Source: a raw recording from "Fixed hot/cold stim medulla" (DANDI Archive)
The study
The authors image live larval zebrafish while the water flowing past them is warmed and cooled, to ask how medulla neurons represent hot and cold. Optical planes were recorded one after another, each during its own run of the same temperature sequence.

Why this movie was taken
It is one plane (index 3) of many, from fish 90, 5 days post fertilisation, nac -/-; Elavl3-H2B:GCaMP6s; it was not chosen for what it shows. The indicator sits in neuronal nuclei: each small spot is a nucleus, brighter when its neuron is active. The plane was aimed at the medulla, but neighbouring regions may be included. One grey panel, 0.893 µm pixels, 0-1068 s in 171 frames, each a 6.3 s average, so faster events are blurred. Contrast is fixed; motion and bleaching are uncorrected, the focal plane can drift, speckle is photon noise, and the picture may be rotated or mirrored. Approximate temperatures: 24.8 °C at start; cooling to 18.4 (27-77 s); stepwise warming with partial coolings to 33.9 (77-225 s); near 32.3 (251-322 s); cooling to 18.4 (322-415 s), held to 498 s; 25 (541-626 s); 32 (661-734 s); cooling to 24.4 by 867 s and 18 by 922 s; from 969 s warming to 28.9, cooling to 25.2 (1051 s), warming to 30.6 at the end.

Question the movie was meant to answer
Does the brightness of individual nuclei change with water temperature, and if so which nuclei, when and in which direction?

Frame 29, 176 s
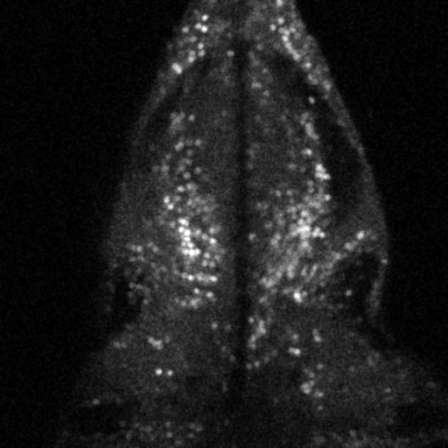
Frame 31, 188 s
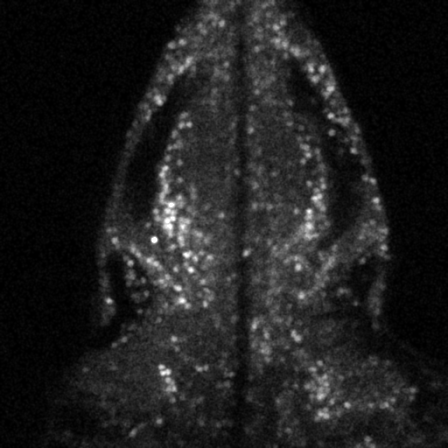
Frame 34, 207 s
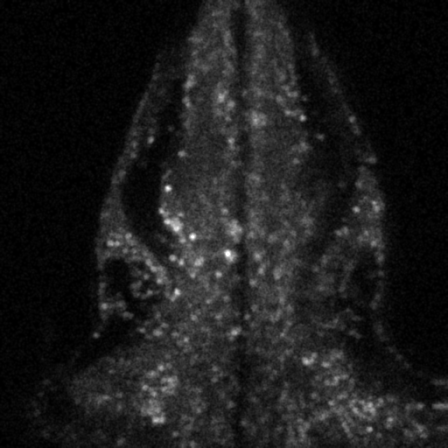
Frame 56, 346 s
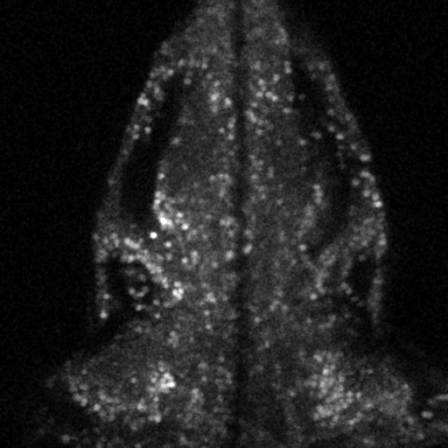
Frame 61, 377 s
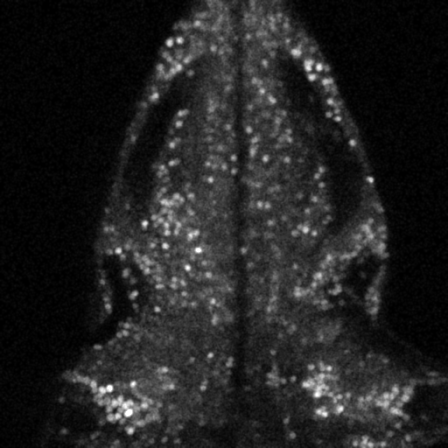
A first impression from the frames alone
The same nucleus seems to brighten at the start of both large warmings. In the close-ups one nucleus at the outer end of the oblique row is modest at 138 s and bright at 151 s. At what looks like the same place, a nucleus not distinct at 609 s is bright at 635 s. Inner members of the row change much less. Both times fall early in warming with most nuclei still in place. The notes treated the first event as an isolated candidate and the row as constant later, so the recurrence is new. Inference: a warm-rise neuron. Caution: a large depth shift follows both times, so an early small shift could bring this one cell into focus.

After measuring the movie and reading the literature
One hindbrain nucleus brightens at both large warmings
A single nucleus beside the midline of one baby zebrafish's hindbrain brightens at both of the two large warmings in this recording, probably because its neuron is more active when warm, although the tissue shifts in depth at the same moments and the same nucleus also flickers when the water is not warming.

The medulla carries neurons that follow water temperature, and the first reader picked one nucleus at the outer end of a short oblique row. It is real: it brightens at 2 of 2 large warmings, more than any of 28 other nuclei measured nearby, while its row neighbours hardly change or dim.

It is not quiet otherwise. It is bright at 126 s, near 24 °C, and at 591 s in steady 25 °C water, and dips at 641 s while warming continues.

The test that would settle the cause, the same cell at constant depth, cannot be run. The tissue shifts in the very frames where the nucleus brightens, and temperature and shift are almost collinear (0.95). What can be done is to compare frames of similar structure. Warm frames exceed cooler ones in 24 of 27 pairs, and in 4 of 4 pairs that share a single cool frame. The nucleus also changes three-fold with no shift. Focus alone is therefore unlikely, though it probably adds to the rise.

Plane 7 of the same fish gives partial support. At the place predicted by registration, two nuclei match our nucleus's pre-drift trace best of 704, with or without temperature removed. The match is absent in the steady 25 °C window, and time-shifting gave nearly as high a value once (0.70). These nuclei are about twice as bright at 29 °C or above as at 22-27 °C at one matched depth (1.26 and 1.13 against 0.53 and 0.45), but hardly different at a deeper one. They rise at the two large warmings and partly at a third, not at three other steps. I infer that our nucleus is one of them or of their class.

Processing: the movie is a 6.3 s average without motion correction. Averaging can blend depths in transit frames (1, 27, 78, 106), and lack of correction produces the focus confound; saturation is negligible (0.05% of pixels). These could enlarge the rise but do not explain the brightness changes without shift.

I judge a warm-active neuron about 70% likely, with coincident spontaneous or movement-related activity the main rival. 'Warm-rise neuron' is too specific: no plateau is seen in the main movie. What drives the cell is untested, and nothing was shown in another fish. Finding such cells is the dataset's purpose; no source paper could be reached, and the only paper opened (PMC11263211) has no such cell. Interest is low.

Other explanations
1. Focus only: a constantly bright, slightly deeper nucleus. For: the shift begins in the same frames (0.15 to 0.95 px, frames 24-25; 0.35 to 1.00, frames 101-102). In plane 7 too, depth explains the pair slightly better than temperature (R2 0.65 against 0.54, and 0.56 against 0.50), and at depth score 0.8-1.2 the pair is nearly as bright at 22-27 °C (1.08, 1.03) as at 29 °C or above (1.20, 1.05). Against: changes without shift, the depth-matched comparisons above, and temperature plus depth fitting better than depth alone (0.78, 0.70). About 0.1 as the whole cause; likely a contributor.
2. Spontaneous or movement-related activity coinciding twice with warming. For: peaks at 126 and 591 s; no swimming record; the match to plane 7 vanishes in the steady 25 °C window (-0.06, -0.15). Against: the largest values fall in warming, and the pre-drift trace recurs in a separate run, which suggests stimulus locking. About 0.2.
3. Another nucleus overlapping in frames 27 and 106-107: possible there, not for frames 25 or 102.
4. A direct effect of heat on the indicator: unlikely, neighbours do not rise together.

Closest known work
Only paper opened: PMC11263211, a review of peripheral thermosensation and thermoregulation, read only by keyword (no match for zebrafish, Haesemeyer or hindbrain). Same broad theme, no such cell. PMC6430828, PMC8996001, PMC7607007: search openings only, none reports warm-active medulla cells. Lead from memory, untested: Haesemeyer and colleagues, 2018, heat-responsive hindbrain neurons in larval zebrafish; the id tried (PMC6078796) was not in the open collection. What is left as new is at most this particular cell and its place; the kind is expected.

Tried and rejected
Regression in the main movie: temperature and shift inseparable. Counts of nuclei rising over 40% at both warmings: 23 of 235 here, 20 of 206 plane 7, 43 of 219 plane 10, 0 of 218 fish 76, 10 of 300 fish 62; drift inflates the fish 90 counts, so they do not support this cell. Plane-7 pair over six warming steps: it rises clearly at the two large ones (0.67 to 1.39 and 0.83 to 1.26; 0.59 to 1.24 and 0.83 to 1.12), in part at 979-1006 s with the depth score not rising (0.53 to 0.68; 0.36 to 0.81), but not at 77-102, 194-214 or 498-541 s; so it does not follow every warming. Frames 15-24 alone do not single out the pair (ranks 43 and 21 of 704). My first description of plane 7 as steady was too strong: its depth score also rises at both warmings (0.31 to 0.75; 0.29 to 0.89).

